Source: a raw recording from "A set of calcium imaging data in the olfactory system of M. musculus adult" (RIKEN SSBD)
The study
Two-photon GCaMP imaging in living adult mice of olfactory sensory neurons, their axon terminals in olfactory bulb glomeruli, and mitral/tufted (M/T) cells. The collection compares activity during nasal airflow (natural breathing, artificial sniffing or continuous flow) and during odors at several dilutions.

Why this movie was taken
It is one odor recording of many, from an anesthetized mouse: M/T cells expressing GCaMP3 (brighter when calcium rises) in the olfactory bulb, probably their dendrites in glomeruli (inferred). Odor and dilution, benzaldehyde 1:1000, are inferred from the file label. Odor times are unknown, no breathing trace is supplied, and the airflow condition is not stated. Both panels show the same 501 x 40 µm strip, 0.66 µm per displayed pixel. Top: fluorescence in gray, fixed contrast, lightly smoothed. Bottom: dF/F against the mean of 1-6 s, blurred by 4 µm; black is no change, red +30%, yellow +80%, white +150% or more, blue -25%, cyan -50%. There are 415 frames, 0.096 s apart, each the mean of 2 scans, covering 0.0-39.8 s of a 40 s recording; no clock is printed. Motion, bleaching and detector offset are uncorrected, so movement or drift can also change dF/F.

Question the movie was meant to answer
Does M/T cell calcium change during a recording with benzaldehyde 1:1000 and, if so, where along the strip, when, and with what time course?

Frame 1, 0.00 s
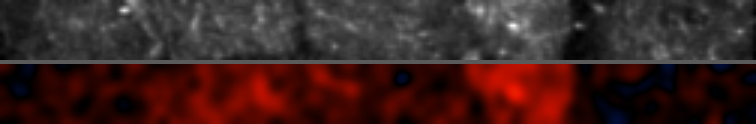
The strip crosses the input layer of the olfactory bulb, where mitral and tufted (M/T) cells probably spread their apical dendritic tufts inside glomeruli. In the mouse, each glomerulus collects axons from sensory neurons carrying one receptor type. Their glutamate depolarizes the tufts, calcium enters through glutamate receptors and voltage-gated channels, and GCaMP3 brightens; periglomerular and other interneurons shape or suppress this drive. Sensory neurons can also respond to airflow itself, so a bulb without odor need not be silent. The recording asks which glomerular territories benzaldehyde recruits or suppresses, and for how long.

Fine GCaMP3-filled processes make a dense neuropil with a few bright spots, divided by darker gaps that are probably glomerular borders or vessels. One territory about 70 µm across, roughly glomerulus-sized, already sits almost 20% above its 1-6 s mean, with spots near 30%, and ends sharply at the widest dark gap; the tissue beyond is near baseline. A weaker elevation of about 10% lies farther along the strip. That confinement suggests a few M/T ensembles are active now, probably spontaneously or with airflow, since general bleaching would affect all the neuropil. Still, one frame cannot exclude local movement, and odor timing is unknown, so this is not yet an odor response.

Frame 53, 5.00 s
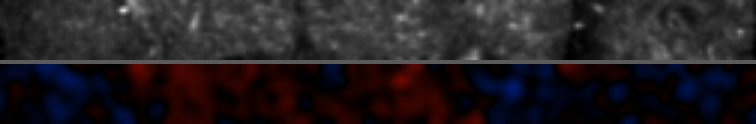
The M/T tufts that began the recording with high calcium return close to rest in about a second, and they do it in steps, because some of them pulse with a regular rhythm. The territory beside the widest gap starts almost 20% up, is nearly as high again at 0.38 s, reaches only 8% at 0.77 s, and is at baseline by 0.96 s. The territory then keeps pulsing every 0.38-0.39 s, about 2.6 Hz, by roughly 7% from trough to peak. The block beside the narrower gap pulses in step with it, while the rest of the strip shows only about 1% or less at this rate.

Anesthetized rodents breathe at 2-4 Hz, and sensory neurons and M/T cells lock to that rhythm even without odor [PMC7378796]. Two glomerular ensembles therefore probably receive airflow-driven glutamate on each breath, and the starting elevation was a stronger version of this drive or a spontaneous burst. The tissue also moves by less than about 0.1 µm in the same rhythm, but it does so across the whole strip, including glomeruli that do not pulse, so movement alone is unlikely. A light-onset artifact remains possible for the first second. No sustained odor-like response has appeared.

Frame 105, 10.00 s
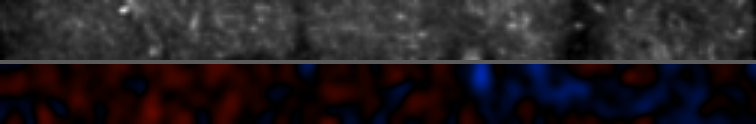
The M/T tufts still show no sustained odor-like response, and the two airflow-sensitive ensembles go on pulsing together at about 2.6 Hz. The territory active at the start and the block beside the narrower gap rise and fall in step, each by about 7-9% from trough to peak, so a single frame can catch them high, as the block is at 8.36 s, or low, as the other is at 9.13 s, when it reads about -10%. The mid-strip, end and far territories stay flat at this rate. Shared timing with selective location fits breathing-linked sensory input that only some receptor types can detect.

Under the pulses, the territory active at the start slips to a mean about 4% below baseline from roughly 7 s and stays there, while the block does not. Less tonic input or more periglomerular inhibition could do this. However, one small structure at its edge dims by about 15% at the same moment, so a slight focus shift may contribute. Beyond the gap, one spot brightens by about 12% for a second or so around 7.5 s, perhaps a single cell or a focus change.

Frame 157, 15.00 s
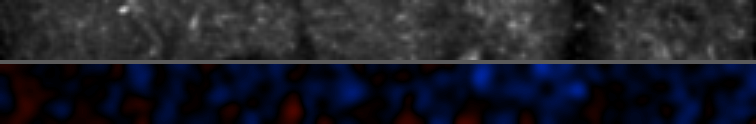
The same two M/T ensembles keep pulsing with the probable breathing rhythm, still with no sustained odor-like response. The pulses in the block beside the narrower gap have strengthened slightly, to about 9% from trough to peak, and its mean rises by 2-3% before returning to baseline by 15 s. At 10.86 s the highest part is a zone about 75 µm wide that includes the seam next to the end territory and half of the block; at 12.50 s it is the part near the narrower gap. Breath-by-breath drive is therefore not uniform across the block, which may hold more than one glomerulus.

The territory active at the start pulses in step with the block but around a mean about 4-5% below baseline, so its troughs, near -10%, are one phase of a cycle rather than separate inhibitory events. The small structure at its edge remains dim while a spot close by brightens by 15-20% for about two seconds, more suggestive of a slight tissue or focus shift than of inhibition. The end territory, which does not pulse, rises by about 8% for a fraction of a second at 14.0 s, probably a brief spontaneous burst.

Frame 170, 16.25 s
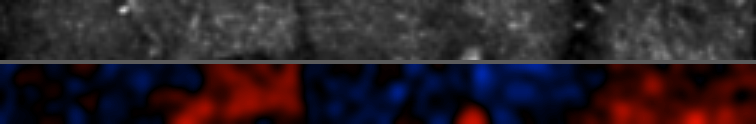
Two separated M/T territories rise together at the end of this interval. The block abutting the narrower gap and the tissue beyond the widest gap are both near baseline at 16.15 s; one sample later, at 16.25 s, they are about 10% and 7% up on average, with spots near 20%, while the territories between them stay flat or slightly low. The far tissue has shown no breathing-linked pulses so far, so its rise is new. Near-simultaneous onset in non-adjacent territories fits odor drive reaching glomeruli with different receptors. One elevated frame cannot yet separate that from a brief burst, but the far tissue has not risen like this before.

The territory active at the start goes through its usual cycles, reading about -12% at 15.38 s, -5% by 15.57 s and +3% at 15.96 s, so this swing is rhythm rather than odor inhibition. Near its edge, one bright structure gains about 20% from 15.77 s, perhaps a cell body, but its persistently dim neighbor keeps a slight focus shift plausible.

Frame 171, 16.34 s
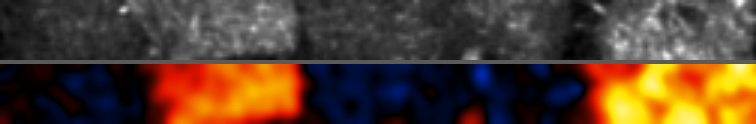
Two M/T ensembles are now firing hard together, and calcium floods their tufts within a tenth of a second. The block abutting the narrower gap climbs from about 10% to nearly 50%, and the tissue beyond the widest gap from about 7% to nearly 70%, with patches above 100%. The rise at 16.25 s was therefore the leading edge of a larger event, the strongest so far. Everything between them stays at or slightly below baseline, and structures hold position, which argues against movement or a light change.

Such steep, simultaneous, glomerulus-bounded recruitment fits strong sensory-neuron glutamate release driving M/T spikes and dendritic calcium entry, probably the first inhalation carrying benzaldehyde, though odor timing is unknown. One of these ensembles already pulsed with the probable breathing rhythm and the other did not, so odor seems to add its own drive on top of airflow. Beyond the gap, a mesh of processes brightens around a dark oval, probably a vessel or unlabelled cell, where the rise is weakest.

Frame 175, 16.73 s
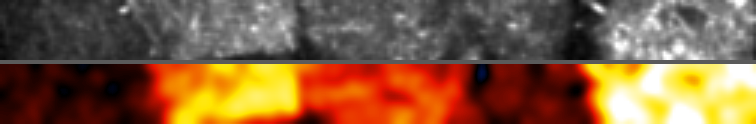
A third M/T ensemble joins the response, while the two already active are driven higher by a second pulse. The first pulse peaks at 16.44 s, at about 55% in the block and 87% in the tissue beyond the widest gap, and sags by about 10% before both jump at 16.73 s to about 75% and nearly 120%. In that same frame the broad territory between the narrower gap and the persistently dim structure leaps from 10% to about 37%, after creeping up from just below rest since 16.44 s.

These shared steps come about 0.38 s after the first surge, the same spacing as the pulses seen before the response. That makes a second odor-laden inhalation likely, with new glutamate release adding calcium before the first load clears, although no breathing trace confirms it. The late territory may receive weaker or slower odor input and need two breaths to fire strongly; delayed mitral firing is another possibility.

The end territory and the one active at the start gain only about 6-11%, so recruitment remains selective; scattered fluorescence or the usual breathing pulse could explain these small rises.

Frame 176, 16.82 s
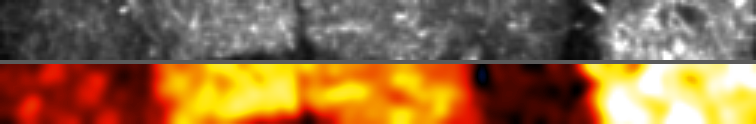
A fourth M/T ensemble, in the end territory, now appears to join, while the third is driven harder. Calcium in the end territory goes from 10% or less to roughly 15-25%, with patches near 30%. The territory between the narrower gap and the dim structure climbs from about 35-45% to 55-75%. The two ensembles that fired first barely change, holding near 80% in the block and above 120% in much of the tissue beyond the widest gap.

Because the block beside it is flat, scattered light cannot easily explain the end territory's rise, so my earlier caution there was probably too strong. This tissue is dim, though, and one patchy frame needs confirmation. The order fits strongly driven glomeruli responding first and weaker ones reaching threshold later, perhaps on a second inhalation.

The territory active at the start falls back to about 5%, despite its intensely active neighbor across the gap. Its tufts probably receive little net excitation; weak input or inhibition could explain that.

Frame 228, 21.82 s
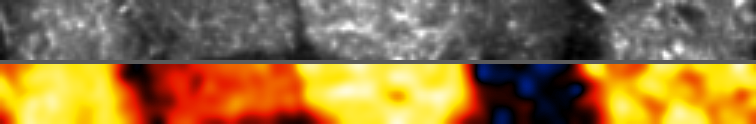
The M/T response is now sustained, but each ensemble is re-excited in pulses about 0.38 s apart, and the balance has changed: the two that fired first relax while the two late ones take over. The pulses swing by roughly 20-30% in the block, the mid-strip and the tissue beyond the widest gap, and are too large and too selective to be movement. This is what repeated odor-laden inhalations would produce. Calcium in the end territory climbs to 85% by 17.69 s and first exceeds 140% at about 18.2 s, then swings more slowly, often over two cycles, between about 85 and 140%, confirming its recruitment. The mid-strip territory builds to 120-140% over several pulses. The block falls from nearly 80% to about 40%, and the far tissue sags from about 120% to 70-100%.

I earlier ranked late ensembles as weakly driven; their size now argues for slower buildup instead. Probably each glomerulus's receptor type sets its own kinetics, with sensory-neuron adaptation or periglomerular inhibition trimming the early ones. In anesthetized mice, habituation to a 30 s odor arises mainly in the sensory neurons [PMC4585128].

A narrow seam beside the end territory rises only about 20%, probably a glomerular border. The territory active at the start keeps its usual pulses around a mean a few percent above baseline, so it shows no odor-evoked inhibition.

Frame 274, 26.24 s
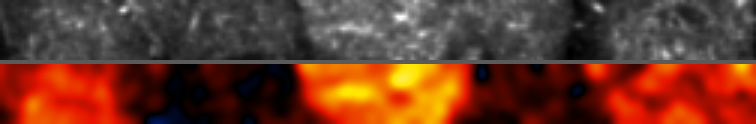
The M/T response declines in every recruited territory and then switches off. Averaged over a second, calcium falls between 22 and 25 s from about 100 to 50-60% in the end territory, 110 to 85% in the mid-strip, 75 to 60% in the far tissue and 35 to about 20% in the block. Sensory-neuron adaptation or growing inhibition could each do this while odor persists. The pulses stay large, and their pattern changes: in the block and far tissue every second one is stronger, 0.77 s apart from 22.40 to 24.71 s, while the end territory peaks at 22.69, 23.46, 24.23 and 25.00 s. Alternating breath depth, or inhibition that outlasts one breath, could explain skipping. The end territory's drop from about 130% to 60% by 24 s is thus partly a trough.

The last large pulse peaks at 25.86 s. The next is almost absent in the four recruited ensembles: by 26.24 s the block has fallen to baseline, the far tissue from about 70 to 27%, and the mid-strip from about 85 to 55%. A shared stop about 10 s after onset suggests odor removal: glutamate release ends, firing drops and pumps clear calcium. The territory active at the start still pulses on time, reaching about 7% at 26.24 s, so airflow drive probably continues.

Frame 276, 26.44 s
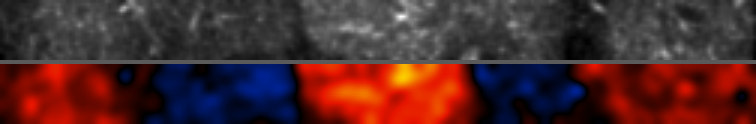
The four recruited M/T ensembles keep losing calcium over 0.2 s, as expected when odor-driven firing has stopped and pumps and exchangers clear the load. The mid-strip tufts fall from about 55% to 34%, the end territory from about 33% to 19%, and the tissue beyond the widest gap from about 27% to 14%. The loss is fast enough, halving in the far tissue within two samples, that little new drive can be arriving.

The block goes from just above baseline to about -7%. Post-odor inhibition, or loss of the airflow-driven tone it showed before the response, could push resting tufts that low, though the dip is still small. The territory active at the start, which never clearly joined, swings from about +7% to -4%, the falling phase of its usual breathing-linked cycle. Its fall therefore need not mean a shared focus or light change. The mid-strip ensemble retains the most calcium, consistent with a larger load or slower recovery.

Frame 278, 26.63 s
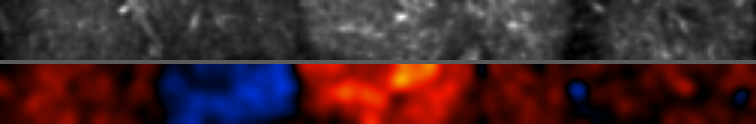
The M/T ensembles now part ways. The block beside the narrower gap sinks below rest, while the territory active at the start rises on its next pulse. The block, among the first to fire, goes from about -7% to about -11%, lowest next to the gap, and stops sharply there. The starter territory rises from -4% to about +10% at 26.63 s, 0.38 s after its last peak. Before the odor these two pulsed in step; now the block misses the beat.

The block's undershoot is therefore probably a real loss of calcium below its resting level, including its airflow-driven share. Periglomerular inhibition, spike-driven afterhyperpolarization, or sensory neurons left unresponsive by the odor could each silence its ongoing drive; fluorescence alone cannot choose.

Elsewhere calcium clearance continues: the mid-strip tufts ease to about 25%, still the highest, the end territory to about 11% and the tissue beyond the widest gap to about 6%.

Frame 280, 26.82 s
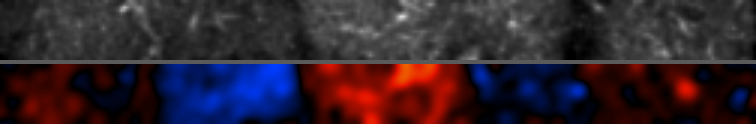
The M/T ensembles keep moving toward or past rest, and the block beside the narrower gap deepens its undershoot. Its calcium signal slips from about -11% to -14% on average, with patches near -23%, and fills the territory more evenly. Because it deepens over successive frames within the same borders and without the pulse it had before the odor, it looks like a loss of resting, airflow-linked activity rather than flicker, though the cause remains open.

The territory active at the start falls from about +10% through +2% at 26.73 s to about -4%, the trough of its cycle. Its spacing, about 0.38 s, is unchanged since before the response, so breathing probably still drives it.

Clearance continues more slowly elsewhere: the mid-strip tufts ease to about 17%, still the highest, while the end territory and the tissue beyond the widest gap come within about 5% of baseline.

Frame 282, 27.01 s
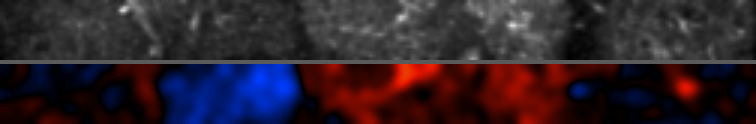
The M/T tufts in the territory active at the start fire on another pulse, while those around them stay quiet or keep clearing calcium. Their signal rises from about -4% through +4% at 26.92 s to about 13% at 27.01 s, across most of the territory and ending at the widest gap. This peak follows the last by 0.38 s, continuing the rhythm that ran before and during the response. Breathing-linked sensory input explains it best, and the lack of matching change in neighboring tissue makes movement less likely, though no breathing trace confirms this.

The block holds its undershoot at about -14% and has almost lost its pulse, although it shared the rhythm before the odor. Airflow presumably still reaches the nose, since the neighbor pulses, so the block's input has been switched off somewhere between its sensory neurons and its tufts. Adapted sensory neurons or ongoing inhibition both fit.

The mid-strip tufts ease to about 10%, with one patch near 30%. The end territory and far tissue reach baseline, except for one spot still about 15-25% up, perhaps a single cell or dendrite recovering slowly.

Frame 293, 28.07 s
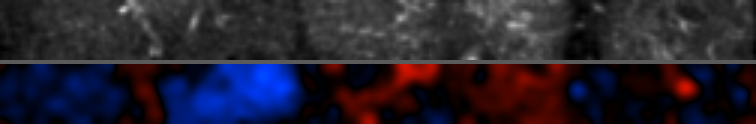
The M/T tufts in the territory active at the start keep pulsing, as they have since the recording began. Their calcium signal drops to about 2% at 27.21 s, returns to about 13% at 27.40 s, and peaks again near 12% at 27.69 s and 9% at 28.07 s. The rate, about 2.6 Hz, is unchanged, which fits breathing-linked input to a glomerulus that the odor left alone. The tissue also moves slightly at this rate, but the neighboring mid-strip and far tissue show no such brightness pulses.

Two other ensembles sit below rest. The block stays near -14% on average and -18% beside the narrower gap, still nearly without pulses. The end territory slips to about -5%, so a mild post-odor loss of resting drive may be more widespread, though bleaching could contribute to so small a change. The mid-strip tufts ease to about 4%, except for bands near 20-25%.

The spot in the far tissue stays about 15-20% up for the whole second, so the slow recovery I suggested now looks less likely than lasting activity or a slight focus shift.

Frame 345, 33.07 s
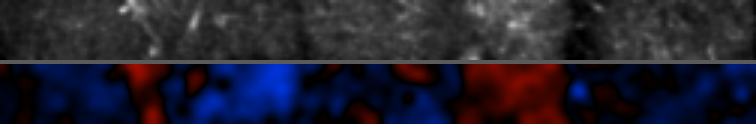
The M/T tufts have largely settled after the response, but the block beside the narrower gap is only slowly regaining its resting calcium. It holds near -13 to -14% until about 30 s, then eases to roughly -9% by 33.07 s, still deepest next to the gap. Its breathing-linked pulses return in parallel, from about 1% to about 4% from trough to peak. Bleaching or a focus change would not restore a rhythm, so suppressed or lost input is more likely. Lasting for seconds, it fits slow inhibition or sensory neurons recovering from the odor better than a brief spike afterhyperpolarization.

The mid-strip tufts drift from about 4% to just below baseline, ending the slowest decay; the end territory stays mildly low at about -4%. The far-tissue spot fades by about 29 s and returns weakly near 32 s, so it probably reflects its own activity or focus rather than slow clearance.

The territory active at the start still pulses at about 2.6 Hz, by 10-12% from trough to peak and around a mean of about 7-8% until 31 s, then lower. Its pulses peak near 17% at 28.84 s. This ensemble, unlike the block, has kept its airflow drive.

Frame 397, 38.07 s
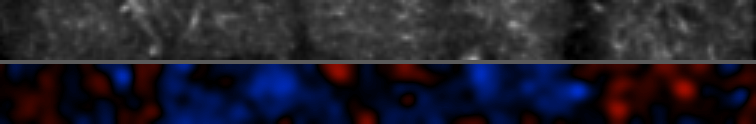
The M/T tufts stay near rest with no second odor-like response, and the block beside the narrower gap continues to recover. Its mean climbs from about -10% at 33 s to -6% at 36 s and about -4% by 38 s, still lowest next to the gap, and its pulses regrow to about 6% from trough to peak, approaching their pre-odor size. Recovery of resting calcium and of breathing-linked drive together, over some 12 s, points to one suppressed input coming back, probably sensory neurons recovering from adaptation or inhibition wearing off. Uniform bleaching fits poorly, because the end territory is near baseline and the far tissue slightly above it.

The territory active at the start keeps pulsing with its usual strength but around a lower mean: it steps from slightly above baseline to a few percent below at about 34.7-35 s and averages about -7% at 36 s. Single low readings, down to about -11%, are troughs of this rhythm. The small structure at its edge dims with it, so a slight focus shift could contribute. A similar step happened before the odor, so benzaldehyde inhibition is an unlikely cause.

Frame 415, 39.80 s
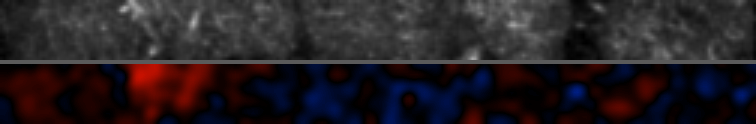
The M/T tufts end the recording with airflow-linked pulses rather than a second odor-like response. The territory active at the start pulses around a mean of about -5%, with peaks at 38.94, 39.32 and 39.71 s or just after; it reads about -12% at 39.51 s, across its full width, and is back near baseline at 39.80 s. The 0.38 s spacing matches the rhythm seen from the first second, so breathing-linked drive fits best, with slight tissue movement possible.

The block beside the narrower gap pulses in step, falling to about -9% at 39.13 s and reaching just above baseline at 39.80 s, when the zone toward the end territory is about 11% up. Its mean is now within about 3% of rest, so its recovery is nearly complete. The halves differ enough that the block may contain two glomeruli.

Overall, four territories answered the probable benzaldehyde drive for roughly 10 s, pulse by pulse, with different onsets and decays; one did not clearly join, yet kept its airflow rhythm throughout.

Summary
In each glomerulus, sensory axons carrying one receptor type excite M/T tufts. Calcium enters, GCaMP3 brightens, then pumps clear it. Before 16 s, two ensembles, the block beside the narrower gap and the territory active at the start, pulsed together every 0.38-0.39 s (about 2.6 Hz) by about 6-9%, probably with breathing-linked airflow; the rest were nearly flat. At 16.25 s, the block and the tissue beyond the widest gap rose together; a second pulse 0.38 s later carried them to about 75% and 120%, brought in the mid-strip territory by 16.73 s and the end territory at 16.82 s. Both late territories built up to about 140%. All four were re-excited pulse by pulse and declined from about 20 s, the block proportionally early and the mid-strip least. The last large pulse peaked at 25.86 s; then calcium fell everywhere it had risen, probably as odor drive ended. The mid-strip tufts returned to baseline by about 31 s. The block fell to about -14% and lost its pulses; both recovered almost fully by the end. The territory active at the start never clearly joined and kept pulsing.

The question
Yes, M/T calcium changes strongly, but the movie answers only partly because odor timing and airflow condition are unknown and no breathing trace is supplied. Four territories respond: two from 16.25 s, the mid-strip one from about 16.6 s and the end territory at 16.82 s. Activity lasts roughly 10 s and consists of about 25 pulses; at 26.24 s the block is already at baseline while the other three are still elevated. Where, when and how long are well shown, and the response far exceeds the airflow-linked pulses before and after it. That benzaldehyde caused it is likely, not proven, without odor timing or a blank trial. Percentages are relative to a baseline with the detector offset left in, so true fractional changes may be larger.

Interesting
1. Airflow and odor recruit overlapping but different ensembles: one territory pulses without clearly joining the response, two or three respond without pulsing beforehand, and the block does both. In anesthetized mice, sensory neurons and M/T cells lock to breathing without odor [PMC7378796]. The tissue also moves by about 0.1 µm at this rate, but everywhere, so movement alone cannot explain pulses in only some glomeruli. Confidence is high for the rhythm, moderate for its airflow origin. A breathing trace and naris closure or continuous flow would test it.

2. After the response the block lost its resting calcium and its airflow pulses together, and regained both over about 12 s, while its pulsing neighbor kept the rhythm. Focus drift or bleaching does not explain this. Sensory-neuron adaptation is attractive, since habituation to a longer odor is mainly peripheral [PMC4585128], but periglomerular inhibition is equally possible. Terminal imaging in the same glomeruli and local GABA-receptor block would separate them.

3. Early onset did not predict the largest or most lasting response: the late territories grew largest, and the mid-strip one declined least. From about 22 s the block and far tissue favored every second pulse, and the end territory peaked between those beats. Alternating breaths or inhibition lasting longer than one breath could produce this. The pattern is clear in this one trial, the cause uncertain; repeated trials with a breathing trace would test it.

